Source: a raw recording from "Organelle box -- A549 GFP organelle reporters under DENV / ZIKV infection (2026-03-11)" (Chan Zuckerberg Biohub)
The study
Live A549 human lung adenocarcinoma cells, each well carrying one GFP-tagged organelle marker (six in all), were imaged in 3D every 6 h on a spinning-disk confocal, in two uninfected wells, one dengue-infected and one Zika-infected well per marker. The collection pairs label-free phase with organelle reporters.

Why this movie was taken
It is one of nine fields of the dengue well C6, not chosen for what it shows. Left panel: GFP-tagged GOLGA2, a Golgi marker, as a maximum projection that may not span the cells' whole depth, reduced in size, gamma 0.7, brightest parts may saturate. Right panel: phase of the same field, one plane, reconstructed from brightfield. Four frames at 0, 6, 12 and 18 h after the first; filming began a few hours after virus was added, dose not given. 0.353 µm per pixel. No channel reports which cells are infected, and virtual-stain channels are not shown. Cells can move, divide or detach unseen between frames. No bleaching, drift or focus correction. Other movies show uninfected and Zika wells at the same contrast.

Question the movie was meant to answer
Do the distribution and brightness of the Golgi marker, and the cells' appearance in phase, change over 18 h in the dengue well, and how do they compare with uninfected wells?

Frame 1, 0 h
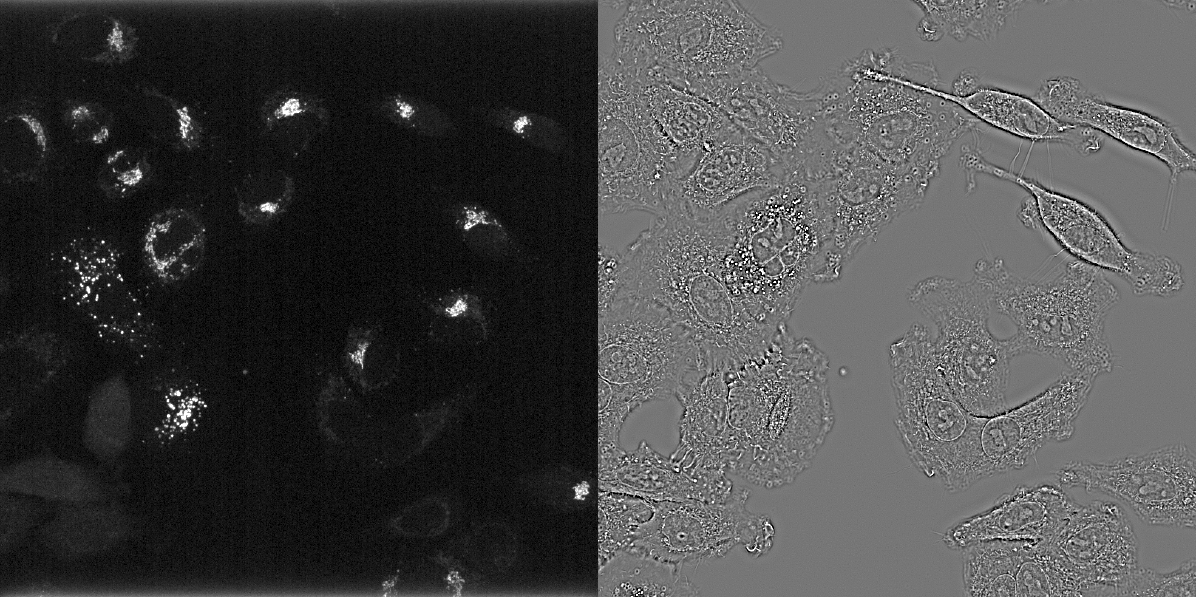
These A549 cells carry GFP-GOLGA2 (GM130), a cis-Golgi matrix protein that helps tether vesicles arriving from the ER and link stacks into a ribbon. Dynein normally gathers that ribbon along microtubules near the centrosome, beside the nucleus. Dengue is known to replicate on ER membranes, bud into the ER and send its particles out through the Golgi, where furin cleaves prM, so the experiment asks whether infection reshapes this organelle or damages the cells.

A few hours after virus was added, most brightly labelled cells hold a compact juxtanuclear Golgi, including the spindle-shaped cells at the edge of the sheet. There are exceptions: one granule-rich cell has Golgi strands curving around and between what look like two nuclei, two small neighbours have Golgi in two masses or a broken ring around the nucleus, and two spread cells carry scattered puncta instead of a ribbon. Open and dispersed Golgi are therefore part of the starting state. The cell cycle, stress, early infection or high reporter expression could each produce them; uninfected wells filmed alongside also contain a few from the first frame, so virus is not required, and nothing here marks infected cells. Expression also varies: some cells show only diffuse GFP, probably reporter not bound to Golgi, and others almost none. In phase, the cells are mostly flat and attached, with clear nuclei and ruffled margins, so there is no widespread cytopathic effect yet.

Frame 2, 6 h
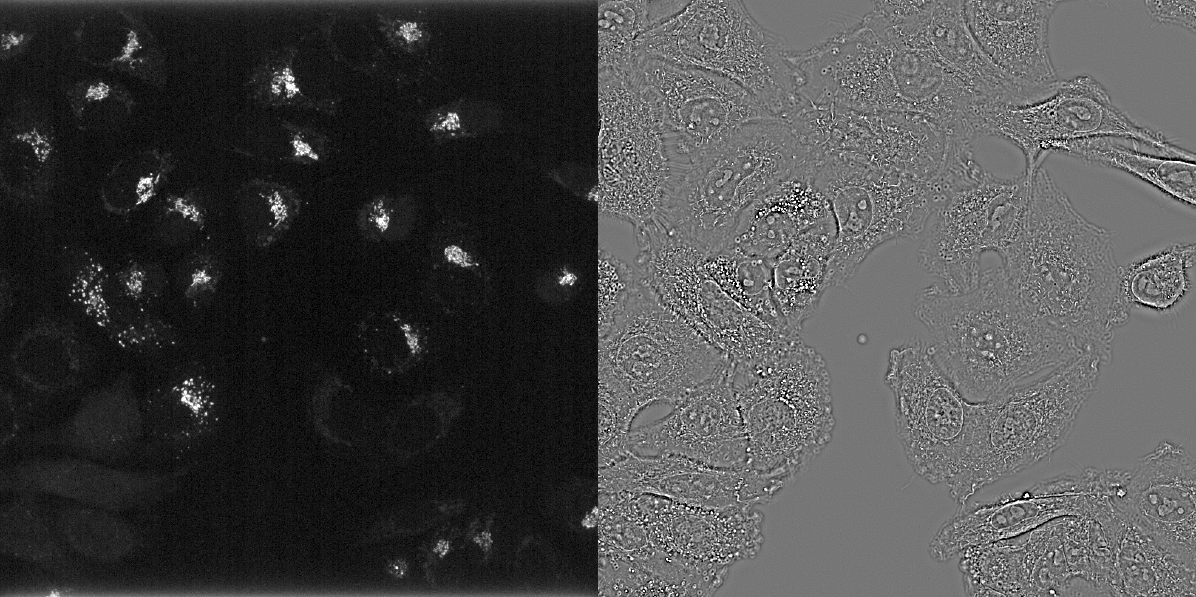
Most reporter-positive cells keep, or have rebuilt, a compact Golgi beside the nucleus, so this field shows no general Golgi dispersal six hours on. The clearest change is where the granule-rich, seemingly binucleate cell lay: its encircling Golgi strands are gone, and several granular cells with distinct borders now sit there, with compact juxtanuclear Golgi. The earlier cell may have been a pair finishing division, whose Golgi fragments dynein then gathered at each centrosome, but with 6 h between frames, neighbours moving in could also explain it.

The two cells with scattered puncta seem to persist nearby, one perhaps with a tighter central cluster. Dispersal lasting this long makes mitosis, which in most cells lasts about an hour, an unlikely cause; infection, stress or reporter overexpression remain possible.

The sheet is also motile and healthy: flat cells now occupy much of the gap where spindle-shaped cells lay, and widespread rounding or detachment is absent. Dengue may still be replicating without visible damage.

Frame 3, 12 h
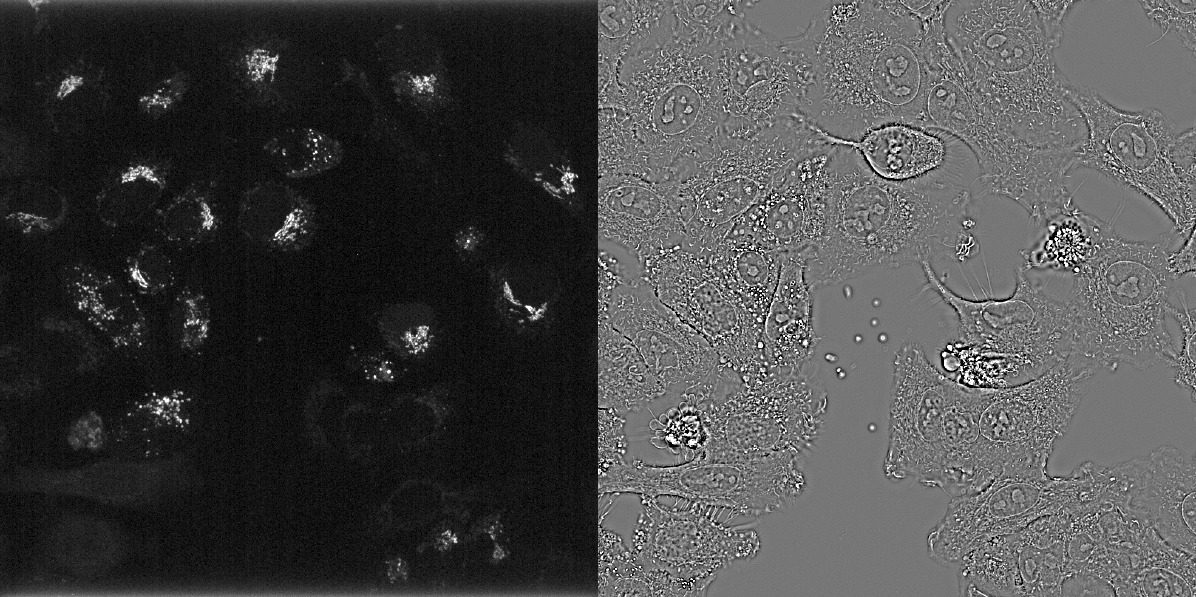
A few cells in the field now appear to be dying, the first clear damage in this movie. Three granular, knobbly bodies lie on or beside flat neighbours, with small fragments nearby and loose particles in the gap. This looks like apoptosis, though no death marker confirms it. One of them, ringed by large membrane blebs, sits where a flat cell with only diffuse GFP lay six hours earlier; that cell is gone, so it has probably rounded up and died, and the body's blotchy GFP is then condensed diffuse reporter rather than a broken Golgi. The other two carry GOLGA2 puncta. In other systems caspases cut golgins, and Golgi breakup often precedes death (PMC4635215), so these puncta could be part of dying rather than direct viral action.

Another cell has retracted into a teardrop trailing a thin tail, its Golgi scattered as puncta. Its nucleus and nucleoli remain visible, so it is not in mid-mitosis; stress or detachment is likelier. The diffuse-GFP cell at the sheet's edge is also drawing back from its neighbour, leaving retraction fibres between them.

Among attached cells the Golgi stays juxtanuclear but is looser, spread more widely or curved along the nucleus: its typical radius is now 3.9 µm, against about 3 µm at 0 and 6 h. Uninfected fields at this time keep tighter Golgi, about 2.6 µm, and show small debris but no comparable shrunken bodies. Dengue is therefore a plausible cause of both changes, but so are differences between wells, such as cell crowding and spreading.

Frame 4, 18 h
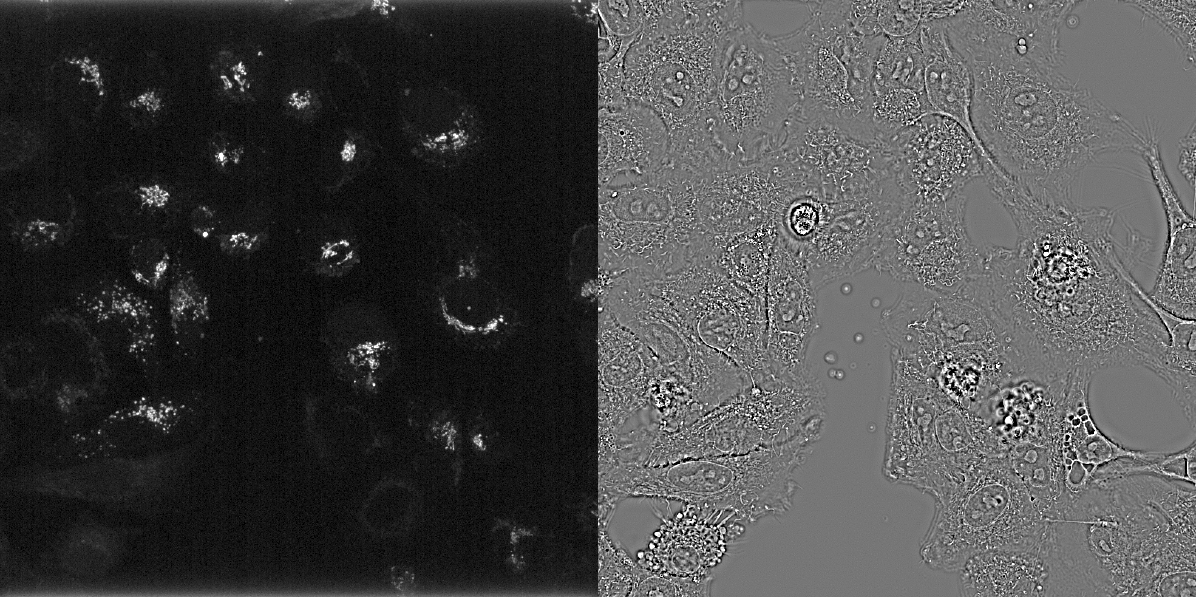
The sheet is still losing a few cells while most of its Golgi stay beside the nucleus. Four granular, corpse-like bodies now lie on or within flat neighbours, one over a spread cell whose Golgi forms a long crescent along its nucleus. Other epithelial cells can engulf corpses, but one plane cannot show whether these do. A small, dense round body with a weak GOLGA2 rim and one bright spot is probably an apoptotic remnant. At the sheet's edge, the diffuse-GFP cell that was drawing back has contracted further and is crowded with vesicles or blebs, probably stress or early death. A stretched cell that has moved into a gap holds vacuole-like chambers along its border but keeps a clear nucleus and nucleolus; these could be vacuoles or openings in a thin margin.

The teardrop cell is gone from its place; flat cells with compact Golgi lie there, so it may have respread, moved, divided or died.

The scattered-Golgi cells persist, and another cell's Golgi encircles a small space, much as one did at 0 h. Attached cells still have somewhat loose Golgi, with a typical radius of 3.6 µm against about 2.5 µm in uninfected fields, although the two groups matched at 0 h. The brightest GOLGA2 signal has dropped by about a fifth since 0 h, but it fades by about 10 to 25% in uninfected fields too, so bleaching, division or lower expression explain it as well as infection does. Across 18 h the Golgi loosens without breaking up generally, and deaths accumulate, beyond what uninfected fields show. That fits an effect of infection, but one dengue well with no infection marker cannot prove it.

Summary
A549 cells normally gather their Golgi beside the nucleus, where dynein-driven transport and tethers such as GOLGA2 (GM130) keep the stacks together. Dengue is known to replicate on ER membranes and mature through the Golgi, so infection could disturb this organelle, but nothing here marks infected cells. At 0 h most brightly labelled cells hold a compact juxtanuclear Golgi, while two carry scattered puncta, a few have split or ring-like Golgi, and others show mainly diffuse or little GFP. By 6 h the sheet is still flat and motile. A granule-rich, apparently binucleate cell with encircling Golgi strands has been replaced by granular cells with compact Golgi, possibly after division. At 12 h three knobbly bodies, probably dying cells, carry blotchy or punctate GOLGA2; one has taken the place of a flat cell with diffuse GFP. A teardrop cell has a scattered Golgi. At 18 h four granular bodies and a small round remnant are present, and a retracting edge cell is covered in vesicles or blebs. Most living cells keep a juxtanuclear Golgi, but it is looser than at the start.

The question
Partly answered. GOLGA2 shows no general dispersal, but the Golgi loosens: its typical radius goes from 2.9 µm at 0 h to 3.1, 3.9 and 3.6 µm at 6, 12 and 18 h. In four uninfected fields it starts the same, about 3.0 µm, and tightens to about 2.5 µm. A second field of the dengue well starts at 3.3 µm and stays there, so it too ends above the controls. The difference from controls is clearer than the change within this field. Brightness does not separate the wells: the brightest signal falls by about a fifth here and by about 10 to 25% in uninfected fields. Phase separates them best. Corpse-like bodies appear by 12 h here and are also present in the second dengue field, while the uninfected fields show small debris and granule-rich patches but no comparable bodies at 12 or 18 h, and become more crowded. This fits a dengue effect. However, there is one dengue well, its fields are not independent, crowding could itself tighten the Golgi in uninfected wells, and no marker shows infection. The Zika well was not compared.

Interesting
1. Scattered Golgi seems to persist for 18 h in two attached cells with intact nuclei, too long for ordinary mitosis. An uninfected field also holds a cell with Golgi spread around its nucleus for 18 h, so reporter overexpression or a tethering or microtubule defect could suffice without virus. Persistence is fairly likely, the cause unknown. Frequent imaging, with tubulin, endogenous Golgi proteins and dengue NS3 or E stained afterwards, would separate these.

2. Corpse-like bodies lie over flat neighbours at 12 and 18 h, and one appears to move from a cell's margin at 12 h to near its centre, above a crescent-shaped Golgi, by 18 h. Neighbours may be engulfing dying cells, which could matter for virus spread. Confidence is low, since one phase plane cannot separate inside from on top. Membrane and acidification dyes with z-stacks would test it.

3. Two cells with only diffuse GFP come to harm: one is replaced by a blebbing body by 12 h, and another at the edge retracts and becomes crowded with vesicles or blebs by 18 h. Reporter that is not on the Golgi might mark a stressed state, but a diffuse-GFP neighbour stays flat throughout and two cells could be chance. Scoring GFP pattern against caspase activity across infected and uninfected wells would test it.

